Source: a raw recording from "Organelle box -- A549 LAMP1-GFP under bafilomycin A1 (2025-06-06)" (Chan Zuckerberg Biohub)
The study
Live, uninfected A549 human lung adenocarcinoma cells, endogenously GFP-tagged at LAMP1 (a lysosome marker), were given bafilomycin A1 (5 or 50 nM), which blocks lysosomal acidification, or the vehicle DMSO. Imaging began about 3 h or 20 h after treatment, with nine fields per condition.

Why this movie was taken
It is one field of well 02, given 5 nM bafilomycin A1 20 h before the first frame, in a collection comparing dose and treatment time. Nobody chose it for what it shows. Top left, LAMP1-GFP; top right, brightfield, one plane; bottom left, nuclear stain; bottom right, merge, GFP green and nuclei magenta. Spinning-disk confocal, 0.349 µm per pixel. Only four frames, at 20, 21.65, 22.65 and 23.65 h after treatment, so cells can move, divide or detach unseen between them. GFP is a maximum projection that may not span the cells' whole depth. Fluorescence is reduced in size and shown at gamma 0.7 with fixed contrast; the brightest parts can saturate. Bleaching, drift and focus are uncorrected. Fields of one well may overlap and are not independent replicates.

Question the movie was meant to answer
How are LAMP1-GFP distribution, brightness and cell appearance in cells under low-dose bafilomycin A1, and do they change between 20 and 23.65 h?

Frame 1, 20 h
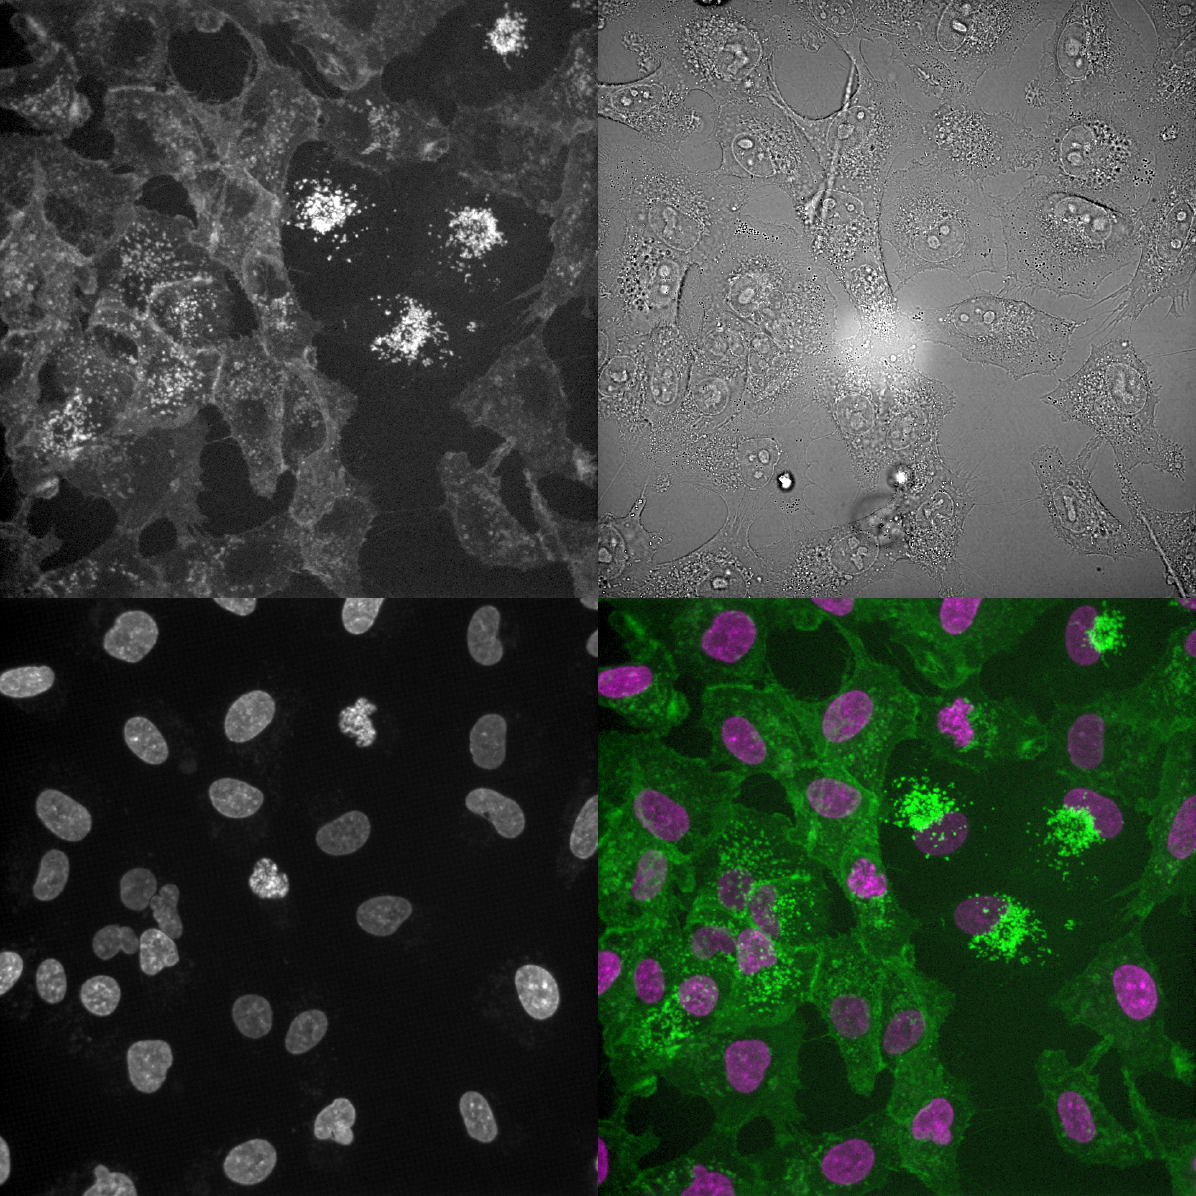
LAMP1 is a heavily glycosylated protein of late endosome and lysosome membranes, delivered from the Golgi either directly or by way of the cell surface (PMC13193097). Normally the V-ATPase pumps protons into these compartments, activating hydrolases that digest endocytosed and autophagic cargo. Bafilomycin A1 blocks that pump; the experiment asks how 5 nM, already present for 20 h, affects lysosome abundance and position and the cells carrying them. LAMP1-GFP marks the compartment, not its pH.

The population is strikingly mixed. Four cells pack intense LAMP1-GFP puncta beside the nucleus, probably around the microtubule-organizing centre, with a few outliers and little signal elsewhere. Most neighbours carry dim puncta and a diffuse signal that traces edges and cell contacts, suggesting LAMP1 at the plasma membrane; a group on the left has intermediate, scattered puncta. In the collection's vehicle fields that I compared, nearly every cell holds bright puncta and edges are faint, whereas two other 5 nM fields of this well are mostly dim and edge-traced. The dim state may therefore reflect treatment, or a difference between wells; the four bright cells may respond less or carry more tagged protein.

Most cells remain spread and attached, with smooth nuclei and clear nucleoli. Several hold dark perinuclear granules, possibly vacuoles or lipid droplets. Some nuclei are lobed, and two contain clumped, bright chromatin, perhaps early mitosis, though death is not excluded.

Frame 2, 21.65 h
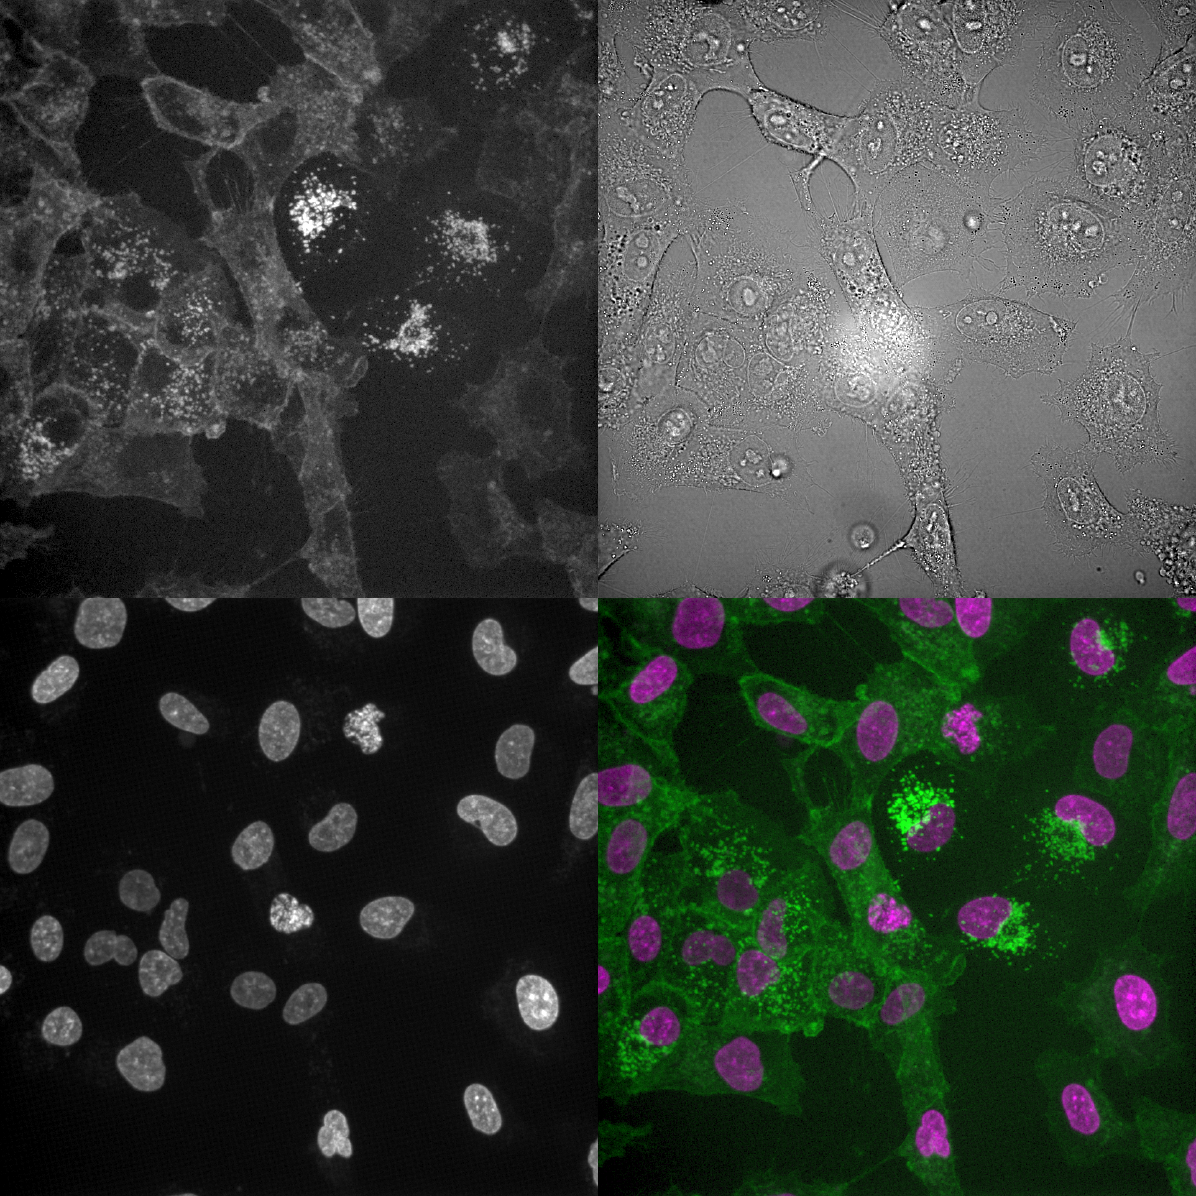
The cells are still moving and pulling on one another, so 5 nM bafilomycin has not halted motility here. Some have crept away from neighbours along the lower left, opening bare substrate, while the central column has narrowed into a stretched strand. At its lower end, a cell that had lain against a neighbour is now joined to it only by a thin LAMP1-lined tether, as that neighbour's nucleus has moved out of view; a stretched remnant of their contact is likely.

The same four cells keep their strong LAMP1-GFP puncta, and the dim cells stay dim, which favours a stable difference between cells over a passing state. The cluster nearest the central column remains dense. Two others have loosened, most clearly the one at the upper right, where puncta have scattered around a small core; outward movement along microtubules could do this. The fourth is dimmer and more lopsided but no wider. GFP fades across the whole field, and vehicle-treated fields fade at a similar pace, so dimming alone does not show lysosome loss.

The two clumped nuclei have neither divided nor fragmented after 1.65 h, and their cells remain spread, so my suggestion of ordinary early mitosis now looks less likely; stalled or abnormal chromatin condensation fits better. I see no clear new division or death.

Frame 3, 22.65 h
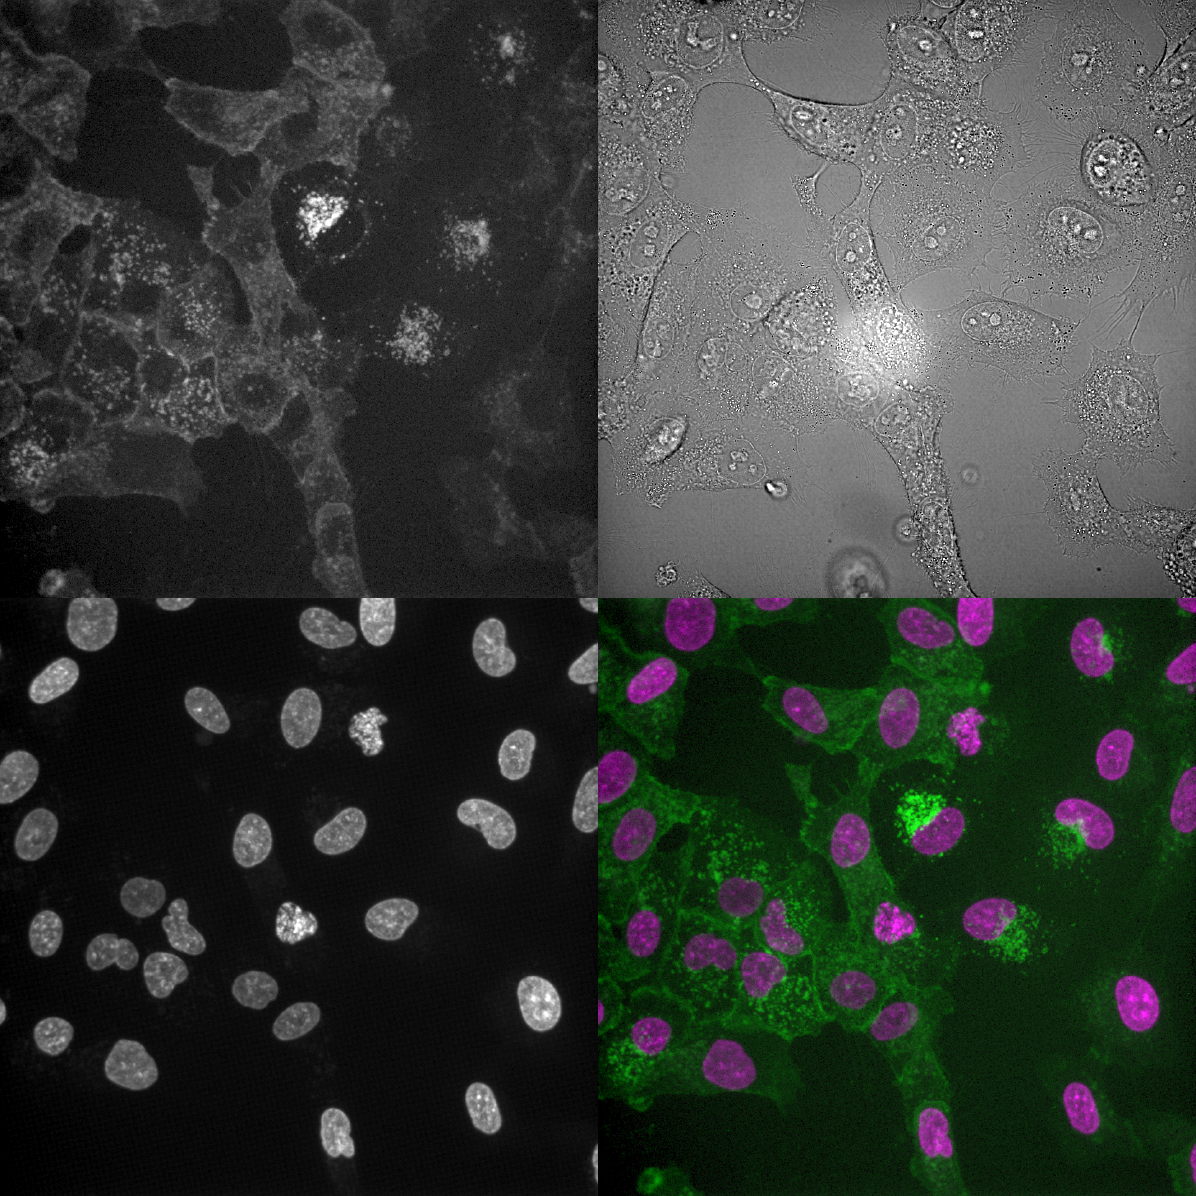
The lysosome clusters in the strongly labelled cells are mostly drawing inward. In the brightest cell, LAMP1-GFP puncta have packed into a tighter mass against the nucleus (radius about 6.7 to 5.2 µm), and the cluster to its right has tightened too (about 6.6 to 4.9 µm). The lower one has lost its lopsided arm and become a rounder cloud with a less intense core, without spreading outward; its change and that at the upper right are small enough for blur to contribute. Dynein-driven transport toward the centrosome could account for the clear packing. Fading is field-wide and similar in vehicle-treated fields, probably largely bleaching, whereas the blurred outlines on the right suggest that GFP focus has shifted there.

The cells keep moving: the lower strand has lost its thin tether, and the elongated upper-left cell has broadened against its neighbour. A LAMP1-dim cell on the right has pulled in to a sharp, granular outline; its nucleus remains intact, so retraction is clear but mitosis or death is not.

Both clumped nuclei persist, now 2.65 h without division or fragmentation, further weakening ordinary prophase.

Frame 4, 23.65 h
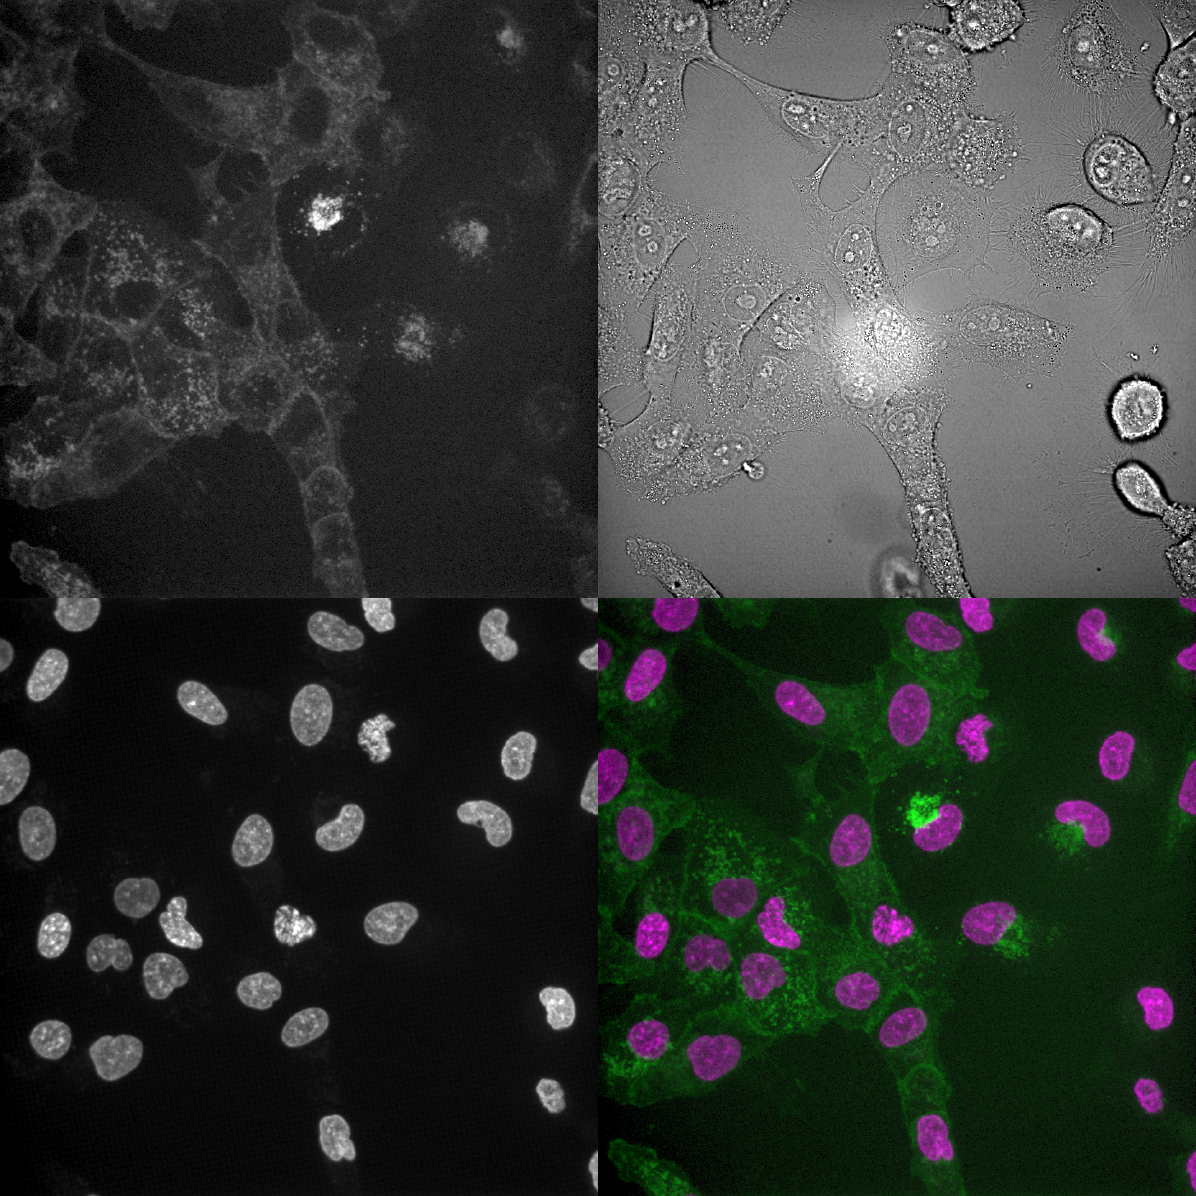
Several cells on the right are contracting and losing their spread shape. Two LAMP1-dim neighbours at the lower right have rounded or drawn into a pear shape, ringed by retraction fibres, and their projected nuclear areas fall from about 262 to 168 and 187 to 106 µm². Cells above have also pulled in, including two of the strongly labelled ones and the cell holding the upper clumped nucleus, now edged with small blebs. Nuclei remain whole without visible mitotic chromosomes, so weakening adhesion or early death seems likelier than division. Vehicle-treated cells in this collection also round and bleb by this time, so the drug is not needed to explain it; light stress or culture conditions could contribute.

All four strong LAMP1-GFP clusters have become more compact, least in the lower one, and the nuclei beside the other three curve more deeply around them. Inward dynein transport and cell contraction could both pack lysosomes near the centrosome and deform the nucleus. The left-hand group keeps scattered puncta.

The upper-left cell is stretched again on a long process. Both clumped nuclei persist at 3.65 h, making ordinary prophase very unlikely; similar nuclei persist in a vehicle-treated field. A lobed nucleus in the left-hand group has become brighter and coarser without shrinking, through condensation or greater stain uptake.

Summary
LAMP1 is carried to late endosomes and lysosomes, which the V-ATPase normally acidifies so that they can digest cargo. Microtubule motors set where these organelles sit. Bafilomycin A1 blocks the pump, but LAMP1-GFP shows the compartment and not its pH.

At 20 h, four cells carried intense LAMP1 puncta beside the nucleus, a left-hand group had intermediate, scattered puncta, and many neighbours were dim with signal along their edges. These differences persisted to 23.65 h. At 21.65 h cells were crawling apart and stretching the central strand, while two of the strong clusters loosened. At 22.65 h two clusters clearly tightened and none spread. By 23.65 h all four were compact, the lower one least, and three adjoining nuclei curved more deeply around them. Inward transport could explain the packing.

Cells on the right had begun to retract by 22.65 h. By 23.65 h two lower-right cells had contracted strongly, with nuclear areas down by roughly 40%, and two strongly labelled cells and one with a clumped nucleus had also pulled in. No division or completed death was visible.

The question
The movie answers this partly. At 20 h, LAMP1-GFP ranges from strong perinuclear clusters to scattered puncta to dim, edge-tracing signal, and most cells are spread. Two other fields of this well are mostly dim and edge-traced, whereas DMSO fields at 20 h and 3 h show bright puncta in nearly every cell (strong puncta near about 90% of nuclei, against 19 to 43% in the three 5 nM fields). A 20 h, 50 nM field also has weaker puncta and clear edges. This suggests that bafilomycin weakens LAMP1 puncta relative to edge signal, but each condition at each time was seen in one well, so it is not proof.

From 21.65 to 23.65 h the strong clusters become more compact. Mean GFP above background falls to about 0.61 of its starting value by 23.65 h, and to 0.61 to 0.64 in the DMSO fields, so the fading is not specific to the drug; bleaching is likely, with a focus shift on the right, and lysosome loss cannot be inferred. Cell appearance clearly changes on the right at 22.65 and 23.65 h, but DMSO cells also round and bleb by the end, so contraction cannot be assigned to bafilomycin.

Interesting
1. Strongly labelled cells concentrate LAMP1 in puncta, whereas dim cells show relatively more at their edges. The dim state dominates the 5 nM fields and is uncommon in the DMSO fields seen, so altered sorting, recycling or exocytosis is possible, with the bright cells less affected; unequal tagging or well differences remain. I am sure of the difference, not its cause. Surface versus total LAMP1 antibody staining, a pH probe in the same cells, clonal sorting and replicate wells would test it.

2. Nuclei beside three compact clusters become more deeply curved by 23.65 h, and two of those cells are visibly contracting. A crowded centrosomal region or cell contraction may press on the nucleus. The curvature is fairly clear, the mechanism speculative. Frequent imaging with centrosome and lamin markers, with dynein or myosin II inhibited separately, could separate these explanations.

3. Two lobed nuclei keep coarse, bright chromatin for 3.65 h without dividing or fragmenting; one of their cells has contracted and blebbed by the end. Premature or stalled condensation, or slow death, is possible. A DMSO field at the same time holds at least three such persistent nuclei, so they are not specific to the drug. Nuclear stain also rises over time in DMSO, so brightness alone does not show condensation. Phospho-histone H3, lamin, γH2AX and cleaved caspase-3 staining would help, and counts across all wells would show whether the drug changes their frequency.

